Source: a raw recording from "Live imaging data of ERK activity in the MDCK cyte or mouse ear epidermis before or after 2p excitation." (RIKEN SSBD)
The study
The authors use 2paRAF, an optogenetic RAF1 switch built on CRY2 fused to mTagBFP2, which absorbs two-photon light and passes the energy to CRY2. Light recruits RAF1 to the plasma membrane, upstream of ERK. ERK activity is read from the FRET/CFP ratio of a nuclear sensor in MDCK cysts, mouse organoids and the ear epidermis of living mice.

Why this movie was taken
It is the photoactivation scan of one cell in a mouse organoid (intestinal, inferred) expressing 2paRAF and the sensor (EKAREV-nls, inferred). Baseline and follow-up are separate recordings. Every frame delivers activating light, from time 0. Only a hand-drawn region is illuminated; the black surround and its border are not cell edges. One plane, 10 frames, 52.3 ms apart, 0 to 0.47 s; field 14 x 8.5 µm, enlarged 8x from 0.265 µm pixels. The wavelength is uncertain (810 nm in the file name, 880 nm in the header). Grey is the mean of the two sensor channels (CFP and FRET, inferred), at fixed contrast: sensor brightness, not ERK activity. About 24% of raw pixels saturate, so bright nuclei are flat white. Two other unlabelled channels are not shown. Vibration or scan artefacts can alter outlines at this speed.

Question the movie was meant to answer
None by itself; it documents the light delivery. What can be asked is whether sensor brightness or outline in the illuminated region stays the same or changes during the scan.

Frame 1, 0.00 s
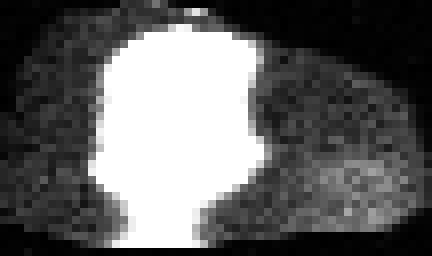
The system is an epithelial cell in a living mouse organoid, probably intestinal, carrying a light switch at the top of the RAF-MEK-ERK cascade and an activity sensor at the bottom. In 2paRAF, mTagBFP2 absorbs two-photon light and passes the energy to CRY2, whose activation brings RAF1 to the plasma membrane. There RAF1 can phosphorylate MEK, which phosphorylates ERK; active ERK enters the nucleus and changes the sensor's FRET/CFP ratio. Growth factor receptors normally start this cascade through RAS, so the light bypasses them in a chosen cell.

The scan has just begun, and the cell is receiving its first dose. The nucleus holds the sensor so strongly that it saturates, about 5-6 µm across, which fits nuclear targeting. The narrow extension below it is cut off by the illuminated region, so it could be part of the same nucleus or the edge of another. The dim surroundings are probably cytoplasm or neighbouring cells, and the slightly brighter patch to one side may be a weakly expressing or out-of-focus nucleus.

Photochemistry can start at once, but in other cells RAF1 recruitment takes seconds and ERK activation minutes. This frame therefore shows where sensor sits, not how active ERK is.

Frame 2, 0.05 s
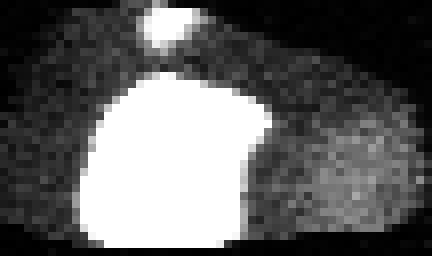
The cell keeps receiving activating light, but what changed over these 52 ms is probably where the scan sampled the tissue, not the biology. The nucleus's upper edge lies about 1.6 µm lower. A second sensor-rich body now shows above it, nearly in line with the nuclear top and almost joined to it, so it is probably the top of the same nucleus, crossed once before the tissue dropped and again afterwards. The narrow extension below is replaced by a broad bright area.

Moving that far would require about 30 µm/s. In intestinal organoids, nuclei travel about 25 µm per hour, and 60 during the migration before division [PMC5702049], and RAF1-ERK signalling cannot reshape a nucleus this fast. The weakly labelled neighbouring patch extends upward while the nuclear top drops. Vibration during the line scan explains this better than active movement, because each line catches the tissue at a different moment.

New sensor expression is also too slow to add the second body. Saturation hides any intensity change inside the nucleus, so ERK activation remains untested.

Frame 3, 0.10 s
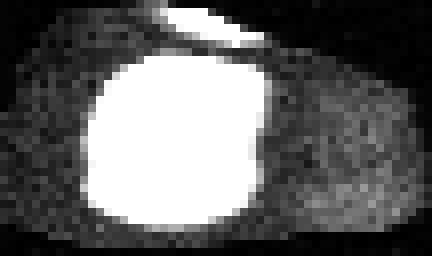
The targeted cell's nucleus is most likely an intact, rounded body whose shape has not responded to the light. Its lower edge, cut off in both earlier frames, now closes within the illuminated region above a strip of dim cytoplasm. The whole sensor-filled outline is about 5.5 µm across, so the broad bright area at 0.05 s was probably this nucleus's lower part.

The nucleus's upper edge has risen about 0.7 µm, partly reversing its earlier drop, while its upper right corner rose more, about 1.1 µm. A back-and-forth, uneven shift within 52 ms fits vibration during the line scan better than cytoskeletal pulling. The body above the nucleus at 0.05 s is gone, and an oblique band of sensor signal, centred over 1 µm to its side and trimmed by the region's border, shows instead. The dim gap, under 1 µm wide in places, suggests that the band is a neighbouring nucleus, with thin cytoplasm and probably cell membranes between.

CRY2 activation may be accumulating unseen; saturation and the averaged channels leave ERK activity unreadable.

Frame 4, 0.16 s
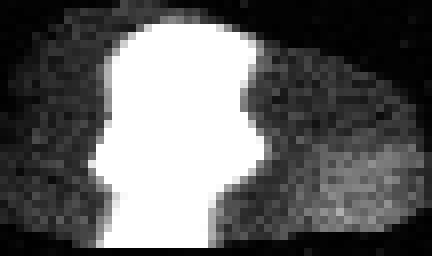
The nucleus is probably still a compact body that has not responded to the light. Its apparent waist and straight-sided extension, about 3.5 µm wide and cut off by the region's edge, replaced a closed, rounded outline within 52 ms. The extension resembles the one at 0.00 s, so this profile has come and gone, unlike progressive remodelling.

The nucleus's upper edge rose about 1 µm while the top of the weakly labelled patch dropped. Such opposing shifts fit tissue moving up and down during the line scan, which reads the two at different moments and can cross the lower part of one nucleus twice, drawing it out as an extension. A neighbouring nucleus coming into the plane is a less likely source.

The band above has gone from view. A neighbouring nucleus at the edge of the light would vanish like this if the same motion carried it past the border.

CRY2 may be activating, but saturation and averaging still hide any ERK response.

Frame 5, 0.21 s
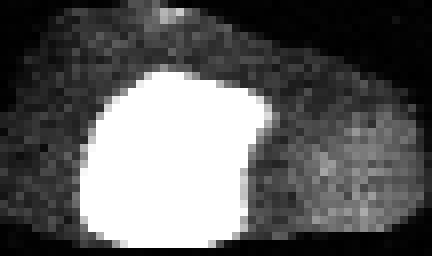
The nucleus has probably kept its shape while the tissue shifted relative to the scan, since its profile has returned to nearly that of 0.05 s. Its upper edge dropped about 1.6 µm, the waist and narrow extension vanished, and a compact body about 5.5 µm wide now almost closes at the region's lower border. At roughly 30 µm/s, this is far too fast for motors hauling a nucleus through cytoplasm.

The weakly labelled neighbouring patch again extends upward as the nuclear top drops. A faint sliver of sensor signal lies above, in the place of the 0.05 s body rather than of the oblique band at 0.10 s, so it is probably the nucleus's own top, barely crossed twice this time. It says little about whether a second nucleus lies beyond the border. A recurring set of profiles suggests repeated vibration, though five frames cannot establish a rhythm.

Nothing here indicates a response to RAF1. CRY2 is still being excited, but its membrane recruitment is not imaged, and the saturated nucleus cannot report ERK activity.

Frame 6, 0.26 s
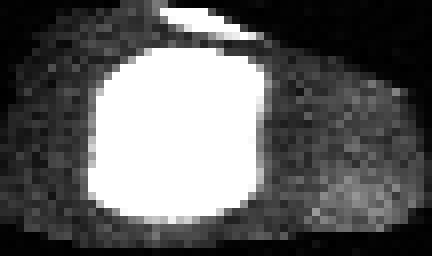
The nucleus most likely remains a closed, rounded body that the light has not remodelled. Its upper and lower edges both rise about 0.8 µm, so it shifts with little change in height, and its lower edge again closes above dim cytoplasm. At nearly 6 µm across, this is essentially the 0.10 s profile. Even this closed outline may be distorted, because tissue moving during the scan can shorten a nucleus as well as stretch it.

The oblique band returns in the same place and shape as at 0.10 s, strengthening the case for a neighbouring nucleus, with a dim gap under 0.5 µm in places. It enters from above while the targeted nucleus rises. The two could still be moving together as a block, if the block vibrates within each frame and the scan reaches them at different moments.

Three profiles have now each recurred three frames apart, about 0.16 s. That favours a repeating vibration, possibly faster than the frames can resolve, over cytoskeletal motors or RAF1 signalling. ERK activity remains unreadable.

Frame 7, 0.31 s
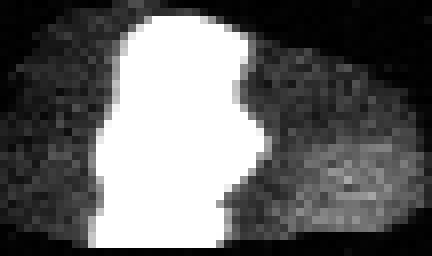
The nucleus has most likely not been remodelled. The tissue's position relative to the scan has probably shifted again, because this is the extended profile of 0.00 and 0.16 s, back when a three-frame repeat predicts it. The upper edge rises about 1 µm, the lower edge no longer closes, and a column about 4 µm wide is cut off by the region's border.

The outline now narrows to under 4 µm, bulges to about 5.5 µm and narrows again. A nucleus deformed by its cytoskeleton would be unlikely to gain and lose such lobes every 0.16 s. Vibration faster than one frame could instead make successive scan lines resample the same nucleus. The neighbouring nucleus above is no longer visible as a separate body, though I cannot exclude that it contributes to the upper lobe.

The weakly labelled patch looks more compact and slightly brighter, probably through resampling too. RAF1 recruitment and ERK activity remain unreadable.

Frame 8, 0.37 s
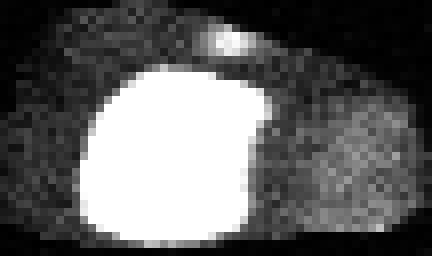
The nucleus has most likely kept its rounded form, and the tissue has again moved relative to the scan. The compact profile of 0.05 and 0.21 s returns for a third time, as a three-frame repeat predicts. The upper edge drops about 1.8 µm (roughly 34 µm/s), the extension and lobes vanish, and the weakly labelled patch again reaches upward.

The match is not exact: the lower edge, merely bright at 0.05 s and almost closed at 0.21 s, now curves shut at the region's border. The vibration may be slightly out of step with the frames, so each cycle samples a slightly different phase.

A spot about 1 µm across with a dimmer rim now lies above the nucleus. It sits about 2 µm to the side of the body seen at 0.05 and 0.21 s and below part of the 0.26 s band, so it is probably the tip of the neighbouring nucleus just dipping into the scan, and not this nucleus's top crossed twice.

Under 0.4 s of light is too short for an expected ERK response, and saturation would hide one.

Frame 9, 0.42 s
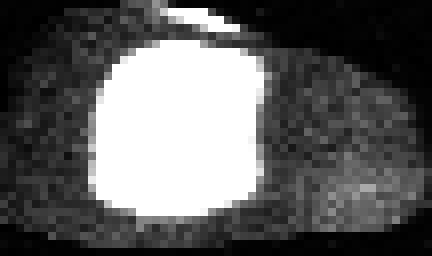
The nucleus most likely remains a closed, rounded body that 0.4 s of light has not reshaped. Its upper edge rises about 1 µm and its lower edge about 0.75 µm, so dim, probably cytoplasmic signal again lies beneath it. At about 5.6 µm wide and 5.9 µm tall, it keeps nearly the same size.

This is the profile of 0.10 and 0.26 s, so all three profiles have now appeared three times in the same order. Progressive signalling or cytoskeletal remodelling would not be expected to reset the nucleus every 0.16 s, whereas a regular vibration would. The weakly labelled patch retreats downward as the nucleus rises, as expected if the scan reads the two at different moments of a vibration faster than the frames.

The band trimmed by the illuminated border is back where it lay at 0.10 and 0.26 s, though thinner. A neighbouring nucleus moving with the same tissue explains it best.

CRY2 excitation presumably continues, but RAF1 recruitment and ERK activity cannot be read here.

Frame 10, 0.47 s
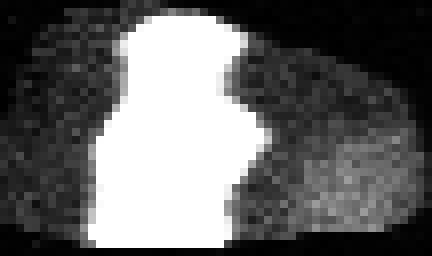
The nucleus has most likely kept its rounded form to the end of this half-second light dose, while the tissue has shifted again relative to the scan. The extended profile of 0.00, 0.16 and 0.31 s returns for a fourth time, on the three-frame schedule. The upper edge rises about 0.8 µm, and the lower end becomes a column over 4 µm wide, cut off by the region's border.

The upper waist is now about 3 µm, and over the four returns it has deepened steadily while the lower constriction, about 2 µm wide at 0.00 s, has filled out. A nucleus squeezed by its cytoskeleton could narrow, but not plausibly within 52 ms; a vibration slightly out of step with the frames would shift the distortion along the nucleus in just this gradual way. The separate upper band is gone, probably because the motion carried the neighbouring nucleus beyond the lit region. The bright part of the weakly labelled patch reaches upward as the nuclear top rises, as it also did at 0.31 s, so opposing shifts were never a fixed rule.

CRY2 has probably been excited, but any RAF1-driven ERK rise must be sought in the FRET/CFP ratio of the follow-up recording.

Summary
2paRAF turns light into a growth-factor-like signal: mTagBFP2 passes two-photon energy to CRY2, which brings RAF1 to the plasma membrane. RAF1 can then activate MEK and ERK, and active ERK changes the nuclear sensor's FRET/CFP ratio. Over this half second the organoid cell most likely received its light dose with no visible response.

Its sensor-filled nucleus, 5-6 µm across, cycled through three profiles: extended and cut off by the illuminated border (0.00, 0.16, 0.31, 0.47 s), compact and low (0.05, 0.21, 0.37 s), and closed and rounded (0.10, 0.26, 0.42 s). Upper-edge shifts reached about 35 µm/s and reversed within 52 ms; nuclei in intestinal organoids move about 25-60 µm per hour [PMC5702049]. A rigid, rounded nucleus and one neighbour, shaken together about 1 µm either way at 45 Hz or faster while scanned line by line, would reproduce nearly all ten outlines, so vibration probably distorted a nucleus that kept its shape. Each return was inexact: in the extended profile the upper waist deepened from about 4.8 to 3 µm while the lower constriction filled out, as expected if vibration and frames were slightly out of step. RAF1 recruitment was not imaged. In fibroblasts, half of a CRY2-RAF1 was recruited by three light pulses 10 s apart, and nuclear ERK was clear after 5 min [PMC3965503].

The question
The movie answers this partly. The sensor outline clearly changed, but repeatedly and reversibly: 0.10 and 0.26 s show nearly the same closed nucleus, while 0.00 and 0.47 s show the extended form. That pattern argues against lasting remodelling by light. In the study's single-cell activation scans of a cyst and of ear skin, the nucleus holds its outline to within about 0.4 µm, so activating light does not by itself make nuclei cycle. Those are other tissues and scan settings, and no unilluminated control shows the same vibration here.

Brightness is answered poorly. The nucleus is saturated in every frame, so neither bleaching nor a rise could be seen. The dim surroundings show no obvious trend, and the weakly labelled patch varies mainly as its sampled extent shifts. ERK activity is not answered at all, because averaging CFP and FRET discards the ratio; the follow-up recording must supply it.

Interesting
1. The sensor-rich bodies above the nucleus are probably two different things. The one at 0.05 s, faint at 0.21 s, lies in line with the nucleus and fits its own top scanned twice. The oblique band at 0.10, 0.26 and 0.42 s and the spot at 0.37 s lie to one side and are not explained by this nucleus; a neighbouring nucleus at the edge of the light explains them, making activation less than single-cell. I am moderately confident. A z-stack with a membrane marker, or a faster scan, would test it.

2. The weakly labelled patch persists beside the bright nucleus. It may be a neighbour with low sensor expression, perhaps also activated, or an out-of-focus nucleus. I am moderately confident that it is a nucleus. A z-stack would separate these, and its FRET/CFP ratio afterwards would show whether ERK rose there directly or later, by signalling between cells.

3. The dim signal around the nucleus could be sensor outside the nucleus, autofluorescence, or mTagBFP2 emission leaking into the CFP channel. If it is mTagBFP2, the activation scan might report where 2paRAF sits. This is speculative. Organoids carrying only the sensor, only 2paRAF or neither would test it.

